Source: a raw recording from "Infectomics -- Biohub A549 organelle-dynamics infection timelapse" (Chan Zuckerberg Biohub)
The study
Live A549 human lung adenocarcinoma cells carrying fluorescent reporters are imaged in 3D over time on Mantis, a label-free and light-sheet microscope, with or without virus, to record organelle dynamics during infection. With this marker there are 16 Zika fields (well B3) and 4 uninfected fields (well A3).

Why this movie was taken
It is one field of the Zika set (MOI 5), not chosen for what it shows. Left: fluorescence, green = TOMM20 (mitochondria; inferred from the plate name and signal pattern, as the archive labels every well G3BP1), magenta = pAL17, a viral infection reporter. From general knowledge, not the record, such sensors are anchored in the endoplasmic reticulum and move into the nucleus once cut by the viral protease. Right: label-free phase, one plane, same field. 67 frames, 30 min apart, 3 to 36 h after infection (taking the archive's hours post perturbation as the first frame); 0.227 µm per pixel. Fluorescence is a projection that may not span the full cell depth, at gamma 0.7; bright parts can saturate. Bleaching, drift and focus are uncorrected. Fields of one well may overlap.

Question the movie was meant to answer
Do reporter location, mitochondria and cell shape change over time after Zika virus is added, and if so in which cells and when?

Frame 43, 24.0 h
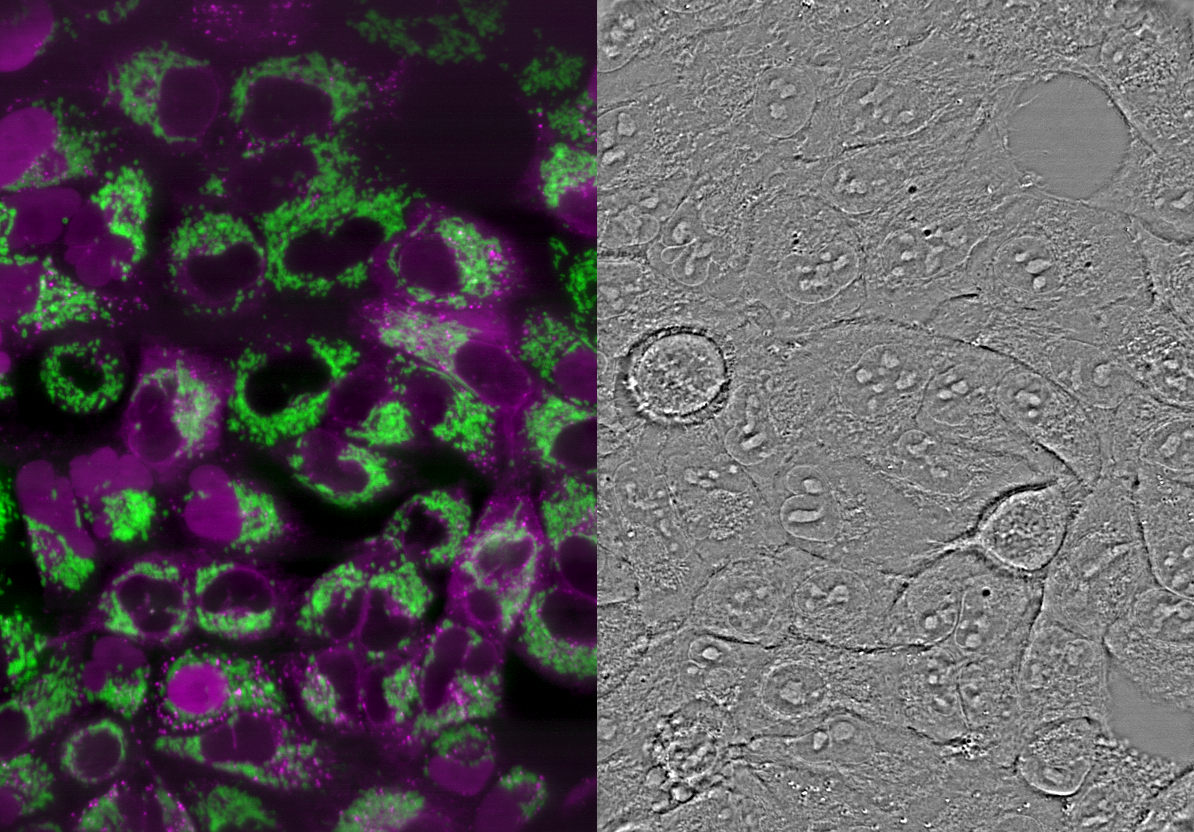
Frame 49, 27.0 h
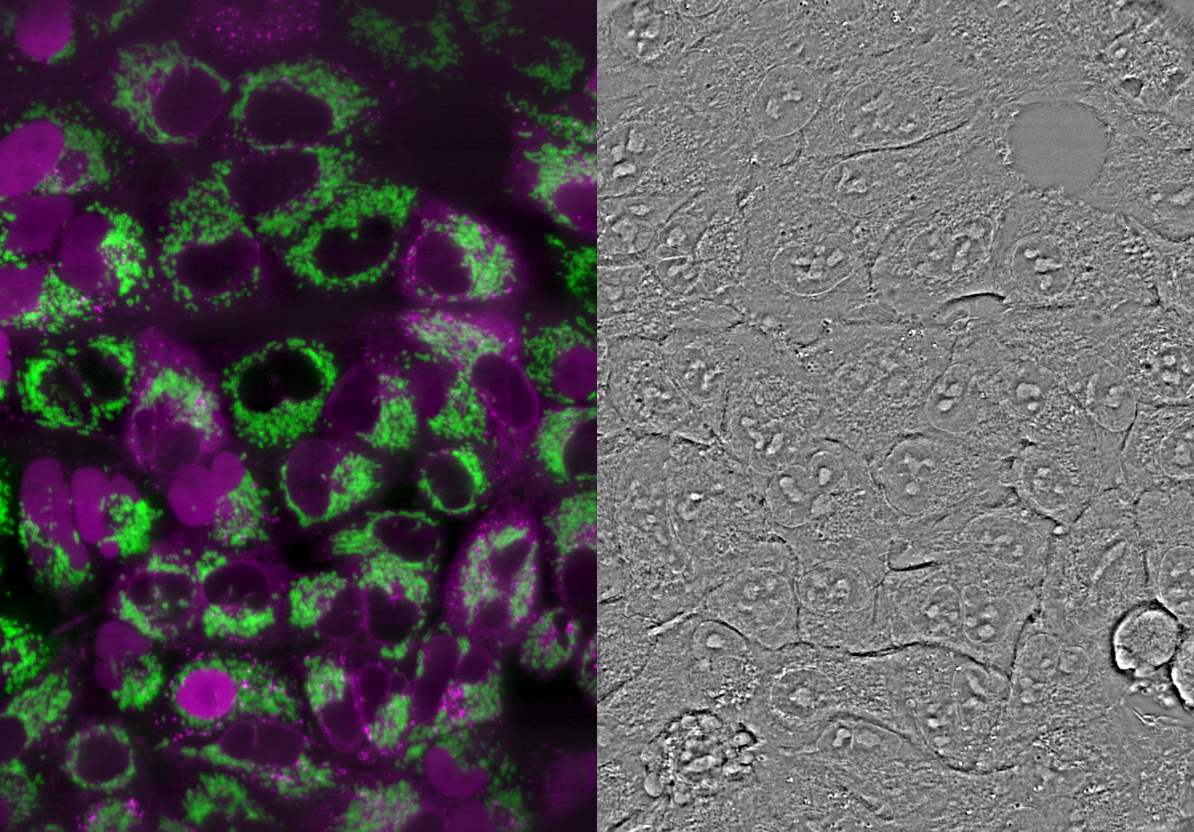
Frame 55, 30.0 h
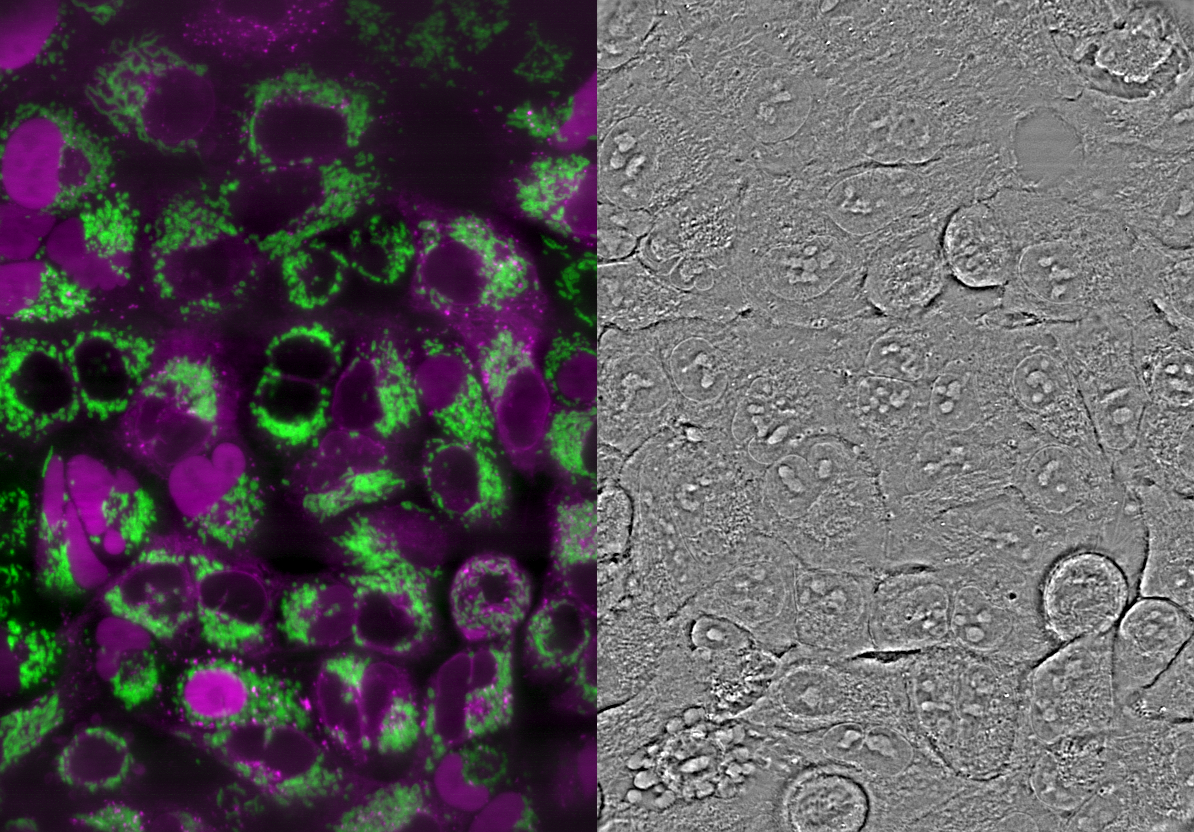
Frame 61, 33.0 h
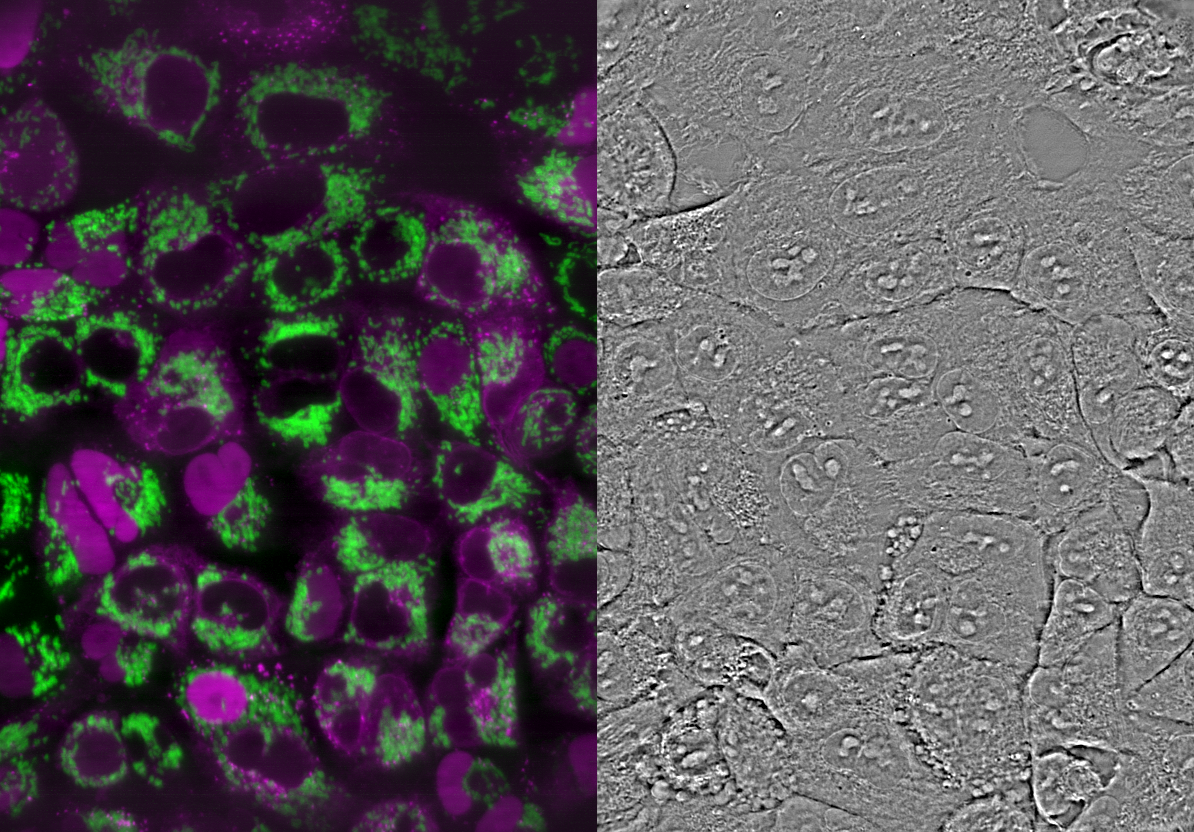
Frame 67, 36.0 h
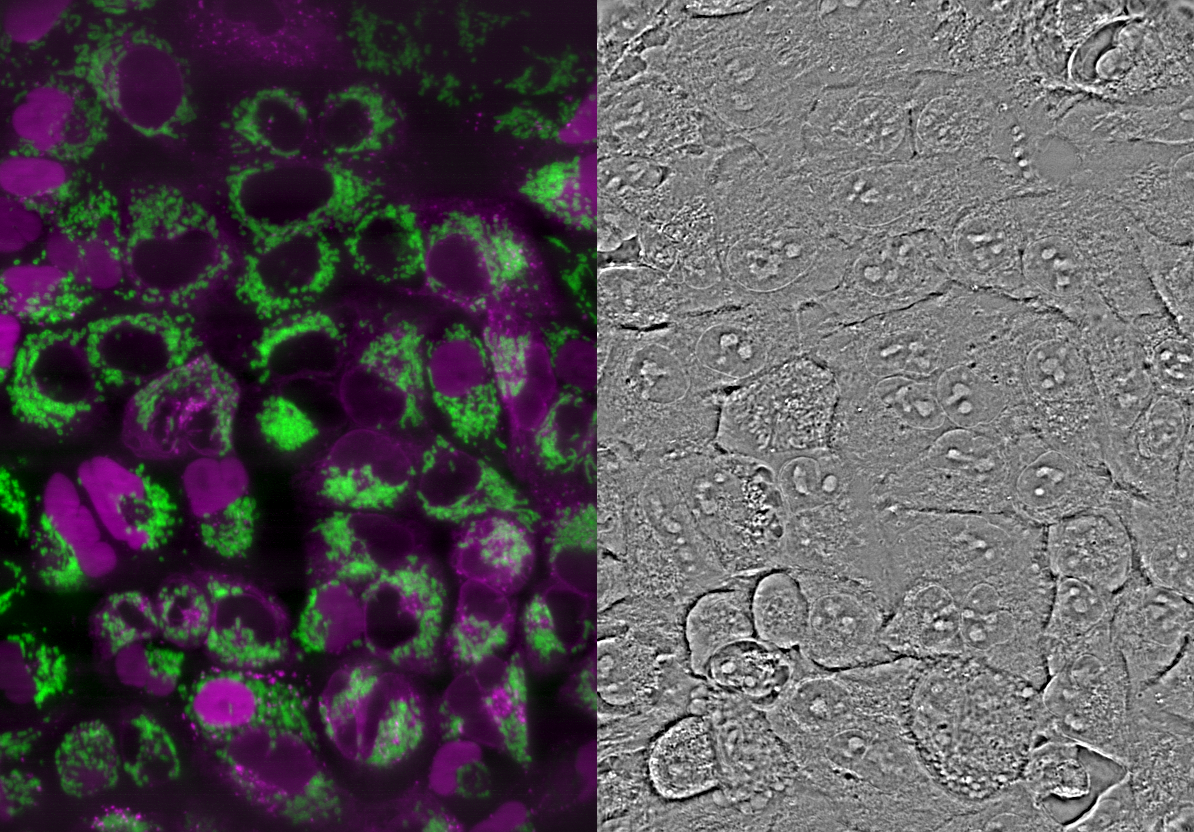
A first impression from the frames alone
A reporter-positive cell divides, releasing nuclear pAL17 at mitosis and re-importing it into both daughters, perhaps with a slow mitosis. Seen: nuclear pAL17 spreads evenly through the whole cell by 32 h. The cell rounds with scattered mitochondria and is still one body at 33 h. It is two bodies at 33.5 h, and both nuclei refill from 34 h. From cell biology, soluble nuclear protein disperses when the envelope opens and is re-imported when it re-forms, so this is a built-in test that the nuclear signal is freed reporter rather than overlying ER. Inference: a cell with viral protease activity can still complete division and pass the cleaved reporter to both daughters. The interval from release to two bodies (about 1.5 h) looks longer than the sphere-to-daughters interval in several dark-nucleus cells (about 0.5 to 1 h), but this is one cell with 30 min sampling.

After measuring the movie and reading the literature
Zika-treated cell divides; reporter refills both nuclei
In a Zika-treated culture, one lung cell whose nucleus was full of the virus-protease reporter spilled it through the cell on entering division, split in two, and both daughter nuclei refilled within about an hour; this is one cell, and nothing shows that its division was slow.

First, what could not be tested: no viral stain, no envelope marker, and mitotic timing was not measured across many cells. The firm claim is one cell in one of three Zika fields.

That cell, at the upper left edge, has a nucleus strongly filled with the protease reporter. At 31.5 h the nucleus is intact; by 32.0 h the filled shape is gone and phase shows nucleoli and outline gone too. Linearised reporter drops from 0.34-0.37 in the nucleus to 0.12-0.16 across the cell, apart from bright dots. At 33.5 h there are two bodies. At 34.0 h both nuclei are refilling (0.21 and 0.27); by 36 h they hold 0.28 and 0.32, while one daughter's cytoplasm dims as its nucleus fills. Together they hold roughly nine tenths of the mother's nuclear amount, an approximate figure from a projection. Saturation, splicing and bleaching do not explain it, and the single-plane phase agrees.

The simplest reading is established cell biology: a soluble nuclear protein escapes when the envelope opens and is imported when it re-forms. The event thus supports the view that nuclear magenta is soluble material, not ER above the nucleus. The cell scored reporter-positive, divided, and gave both daughters positive nuclei. Such daughters would be counted as positive by inheritance (inference).

Infection of this cell is inferred. Strongly filled nuclei are seen in three of three Zika fields and by eye in none of two controls, although an automated score was not zero in controls (31 and 34 cell-hours against 113.5-201.5). In field_B_3_002002 one bright nucleus disperses from 0.44 to about 0.13 and the cell is round when the movie ends, a partial repeat. Against a general rule, one filled nucleus in field_B_3_000001 dispersed and faded without refilling.

Slow mitosis is not supported. The first reader timed the target from reporter release but the comparison cells from the sphere stage, which does take about 0.5-1 h in them. Timed from the sphere, the target takes about 0.5 h. One uninfected cell is a single rounded body for three frames, though most controls look shorter by eye. A modest delay remains possible.

A mitochondria-free pocket beside the mother's nucleus disappears at mitosis and a similar one appears in one daughter. A replication compartment or an ordinary Golgi zone would both fit.

The record has no paper. The nearest I opened uses the same reporter principle in A549 with Zika; passages read there and in a check do not describe dividing positive cells. Divisions in Zika-infected progenitor cultures have been filmed without such a reporter. What is new is only this example.

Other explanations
1. Mitosis slowed by infection (about 7%; n = 1). For: by eye, several other cells of the main movie take about 0.5-1 h from sphere to daughters (frames 27-29, 43-44, 50-52, 52-54), as the first reader said. Against: on that same phase landmark the target is a sphere only at frame 61 and two bodies at 62. One control cell (field_A_3_000000, near 310,145) is a single rounded body for frames 40-42 and two at 43, as many single-body frames as the target has after reporter loss. Limits: that control is timed from rounding, not nuclear loss; most control cells by eye are shorter (0.5-1 h). A systematic comparison over many cells was not done, so a modest delay cannot be excluded.
2. Refilling by fresh cleavage rather than re-import (about 7%). Against: refilling within 0.5-1 h, cytoplasm falling, total not rising. A part played by new cleavage is untested.
3. Magenta over the nucleus is overlying ER (about 2%). Against: smooth fill, immediate spread when the outline vanishes, refilling of new nuclei.
4. Uninfected cell with high nuclear baseline (about 15%). Against: no such strongly filled nucleus seen in two controls; the control mitotic cell had roughly 0.15 before division. For: non-zero automated control score.
5. Death or focus loss (under 1%). Against: two daughters spread with nuclei and mitochondria to the end.

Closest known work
Nearest, PMC5850402 (opened by keyword passages): ER-tethered NLS-GFP released by the Zika protease in live cells, including stable A549 lines; none translocates in mock, and the authors suggest using it to study mitosis. Left as new: one filmed example of a reporter-positive cell dividing with release and refilling; the passages seen do not show this, but I did not read the whole paper or its movies.
PMC9640912 (opened by keyword passages): ER-anchored NLS reporter in dengue-infected U2OS; nuclear signal rises in infected and not mock cells; no passage on mitosis returned.
PMC5180086 (opened by keyword passages): live H2B imaging of divisions in Zika-infected neural progenitor cultures, with laggards, multipolar divisions and progeny death; no protease reporter. Division in infected cultures is therefore known.
PMC13517270 (abstract opening only, not opened): Zika replication compartment next to the nucleus; relevant to the side observation.
Mitotic release and re-import of soluble nuclear proteins is established cell biology. A 2021 reporter paper I recalled (Pahmeier) was not found, so is untested.

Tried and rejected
- Slow mitosis: not supported; like-for-like landmarks remove the difference, and one control cell matches. Not excluded.
- Automated search for other filled-nucleus divisions: recovered the target (track ends at frame 58, two new tracks at 63). I followed up three other endings; the rest I took as threshold crossings or split tracks without viewing each.
- field_B_3_002002 near 391,101: dip, but nuclei still filled; not a division.
- field_B_3_000001 near 84,50: reporter spreads at frames 58-59, then fades without refilling to frame 67. Death, arrest or leaving the imaged depth; unresolved, and counts against a general rule.
- Refill versus first-fill speed: backward track followed bright ER and mitochondria before about frame 36; not used.
- Division rate of filled cells: two mitotic entries in about 450 scored cell-hours over three Zika movies, but the score includes false positives and control divisions were not counted per cell-hour; no claim.
- Pictures stopped after; the follow-up cells in the other Zika movies rest on overview frames and coarse number maps.

